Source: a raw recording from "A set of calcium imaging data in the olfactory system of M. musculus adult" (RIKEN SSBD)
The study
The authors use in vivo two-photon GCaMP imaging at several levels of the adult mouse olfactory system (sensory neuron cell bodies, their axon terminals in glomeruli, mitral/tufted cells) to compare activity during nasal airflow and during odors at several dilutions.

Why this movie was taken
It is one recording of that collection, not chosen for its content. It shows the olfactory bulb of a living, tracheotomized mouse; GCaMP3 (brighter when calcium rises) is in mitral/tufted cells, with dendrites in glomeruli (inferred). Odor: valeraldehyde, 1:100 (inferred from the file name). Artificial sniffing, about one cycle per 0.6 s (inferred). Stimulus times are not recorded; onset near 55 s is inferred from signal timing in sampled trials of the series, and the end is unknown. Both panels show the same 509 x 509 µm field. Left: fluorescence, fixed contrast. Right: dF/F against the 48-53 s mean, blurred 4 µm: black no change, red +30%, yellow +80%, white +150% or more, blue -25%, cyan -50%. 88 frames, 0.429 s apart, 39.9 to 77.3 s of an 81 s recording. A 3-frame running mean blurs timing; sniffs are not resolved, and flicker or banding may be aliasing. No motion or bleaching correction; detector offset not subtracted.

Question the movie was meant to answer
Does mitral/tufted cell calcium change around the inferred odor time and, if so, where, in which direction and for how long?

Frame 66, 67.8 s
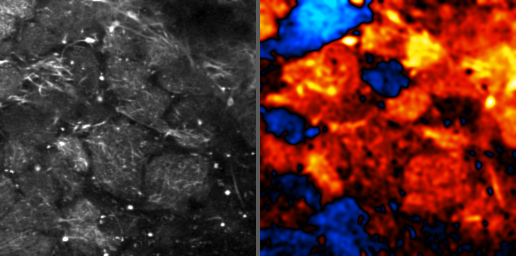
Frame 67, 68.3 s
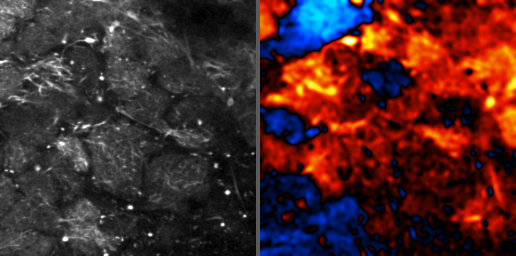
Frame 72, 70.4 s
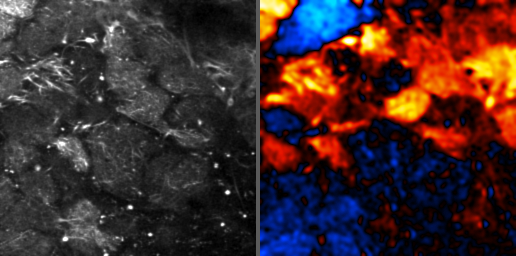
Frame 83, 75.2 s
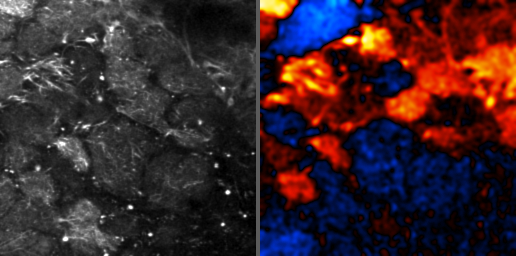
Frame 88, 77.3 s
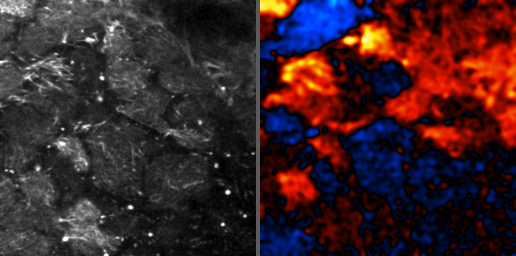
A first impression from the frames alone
One apparently uniform responder splits in two at the presumed odor offset. Seen: from 56 to 67 s the territory is excited as one block with a sharp right border. From 68.3 s its right-hand, finely textured part falls to baseline and in places below it, while the left part with thick dendrites stays strongly raised to the end. A thin raised rim outlines part of the silenced half. Inference: either two glomeruli with similar onset tuning share this outline, or thick dendrites keep calcium high after fine tufts have lost their drive. The persistence of about 9 s, with a regional edge, is long for clearance differences alone.

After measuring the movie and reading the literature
Two neighboring glomeruli switch off differently after odor
In one patch of smell-circuit dendrites in one mouse, all three recordings with the same odor show one half going dark within seconds of the presumed odor end while the other half stays bright for at least nine seconds, most likely because the patch is two neighboring processing units.

What would decide this could not be run: no z-stack, sensory-axon label or second odor comes with the movies. What follows concerns one territory in one mouse, seen in 3 of 3 trials with one odor.

Each glomerulus of the mouse olfactory bulb gathers axons of one receptor type and the dendrites of a small group of mitral and tufted cells. The first reader saw one dendritic territory, excited as a block by valeraldehyde, come apart at the presumed odor offset. The pixels bear this out. The left, coarse-dendrite part is at +76% before offset and still +76% at 69-72 s and +65% at 73-77 s; the fine part of the right oval falls from +72% to +9% and +5%. The fall is half complete at 68.3 s, when other glomeruli of the field also switch off. Across the three trials the left part keeps 98-100% of its plateau and the right 8-19%. Running mean, display gamma, saturation and in-plane drift cannot produce this; out-of-focus light in a single plane can blur it.

Two details change. The block was never quite uniform: before odor the right oval is dimmer with its own border, and during odor it peaks higher and sags faster. And it returns close to baseline rather than below it.

The first reader's second option, thick branches outlasting fine tufts, does poorly: fine pixels of the left part keep 86-90% of their signal, and in both control glomeruli that switch off the brightest processes switch off too. Against me, a few bright processes inside the right oval do persist (70-83%); whose they are was not traced.

The first option, two glomeruli, fits best, at about 75%. Before odor, fluctuations of separated patches correlate 0.31-0.62 within a part and -0.04 to 0.29 across the border. This is modest support: single trials overlap, and during odor the main movie shows strong shared fluctuations (0.44-0.79 across). One glomerulus with two output domains stays possible, about 12-15%; mixed glomeruli are about 5% in normal mice by sensory-axon imaging.

Why the left part stays active for at least nine seconds is untested; lingering odor on sensitive receptors or circuit drive would both do. The nearest opened paper already describes adapting and sustained time courses among bulb cells (PMC4219419); only this side-by-side example is left as new. The source paper was not found in three searches and may show it in Figure S4. It is a clean, repeatable example of a known kind, and a reminder that an odor-period map can merge neighbors that offset separates.

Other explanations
1. Thick dendrites hold calcium after fine tufts lose drive (first reader's second option): about 8% as the main cause. For: inside R the brightest processes keep 0.70-0.83 in 3 of 3 trials, and in L retention rises slightly with brightness (0.89-0.94 to 1.04-1.14). Against: fine L pixels away from thick branches keep 0.86-0.90, although out-of-focus light may contribute; in 2 of 2 control glomeruli that switch off (right, lower-middle) the brightest processes keep only -0.07 to 0.17, so caliber alone does not predict persistence. The few persistent processes in R may be neurites of L or of another cell crossing it; this was not traced.
2. One glomerulus with two microdomains or unlike sister cells: about 15%. For: contiguous outline, common onset, shared fluctuations during odor in the main movie. Against: separate oval before odor, lower cross-border correlation before odor. Mixed glomeruli are rare in normal mice (4.8%, sensory axons, PMC6265328). Not excluded.
3. Focus or motion artefact: about 1%. 3 of 3 trials, steady puncta, no jump at offset.
4. Slow GCaMP3 clearance or bleaching: about 1%. L is nearly flat for about 9 s (0.76 to 0.65) while R, with the same sensor, falls mostly within about 1-2 s.

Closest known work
Nearest, PMC4219419 (opened, passages): two-photon imaging of mitral, tufted and glomerular interneurons with 15 s odors. Same: cells in one bulb show fast-adapting, stable or slow-decaying responses. Differs: cell bodies, not a border between dendritic territories; no map of post-odor persistence seen in the passages read. What is left as new is only this one example: two touching dendritic territories, alike in onset and separated by offset.
PMC6265328 (opened, passages): functional microdomains inside single glomeruli; 4.8% of glomeruli in OMP+/- and in OMP+/+ GCaMP3 mice. Same: one outline, two response domains. Differs: presynaptic, separated by odor tuning, not by offset timing.
PMC5890244 (opened, passages): sister mitral/tufted cells of one glomerulus respond with diverse time courses. Differs: spikes, first sniff, awake.
PMC3610170 (opened, passages): glomerular mitral/tufted GCaMP2; apparent offset responses can come from sniff changes. Differs: no such split in passages read.
PMC3578271 (opened, passages): OFF responses in juxtaglomerular cells. Differs: transient rises at offset, not a persisting region.
PMC6597857, PMC7073388, PMC4585128, all opened, passages: related methods, decay times or habituation; no such split seen.

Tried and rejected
Motion, focus jump, saturation, gamma and bleaching as causes. Branch caliber as the general rule: tested by brightness class in both halves and in two other glomeruli that switch off; fails there. Below-baseline silencing of R: small and inconsistent. Whether the rim neurite and the bright body near (90,40) are one cell: the rim follows L modestly (r 0.40-0.66; with R 0.40-0.45), but the body rises late and correlates negatively with L and R, so one cell is not established. The first split-half correlations (0.77 within L, 0.64 within R, 0.23-0.49 across) used abutting halves and kept shared signal; replaced by separated patches, which lowered the within-L value to 0.44. Pre-odor correlations without high-pass filtering were noisy (thick with fine L only 0.17-0.36). The first edge width, about 35 um, averaged over a slanted border; row-wise fits are narrower but fail in some rows.

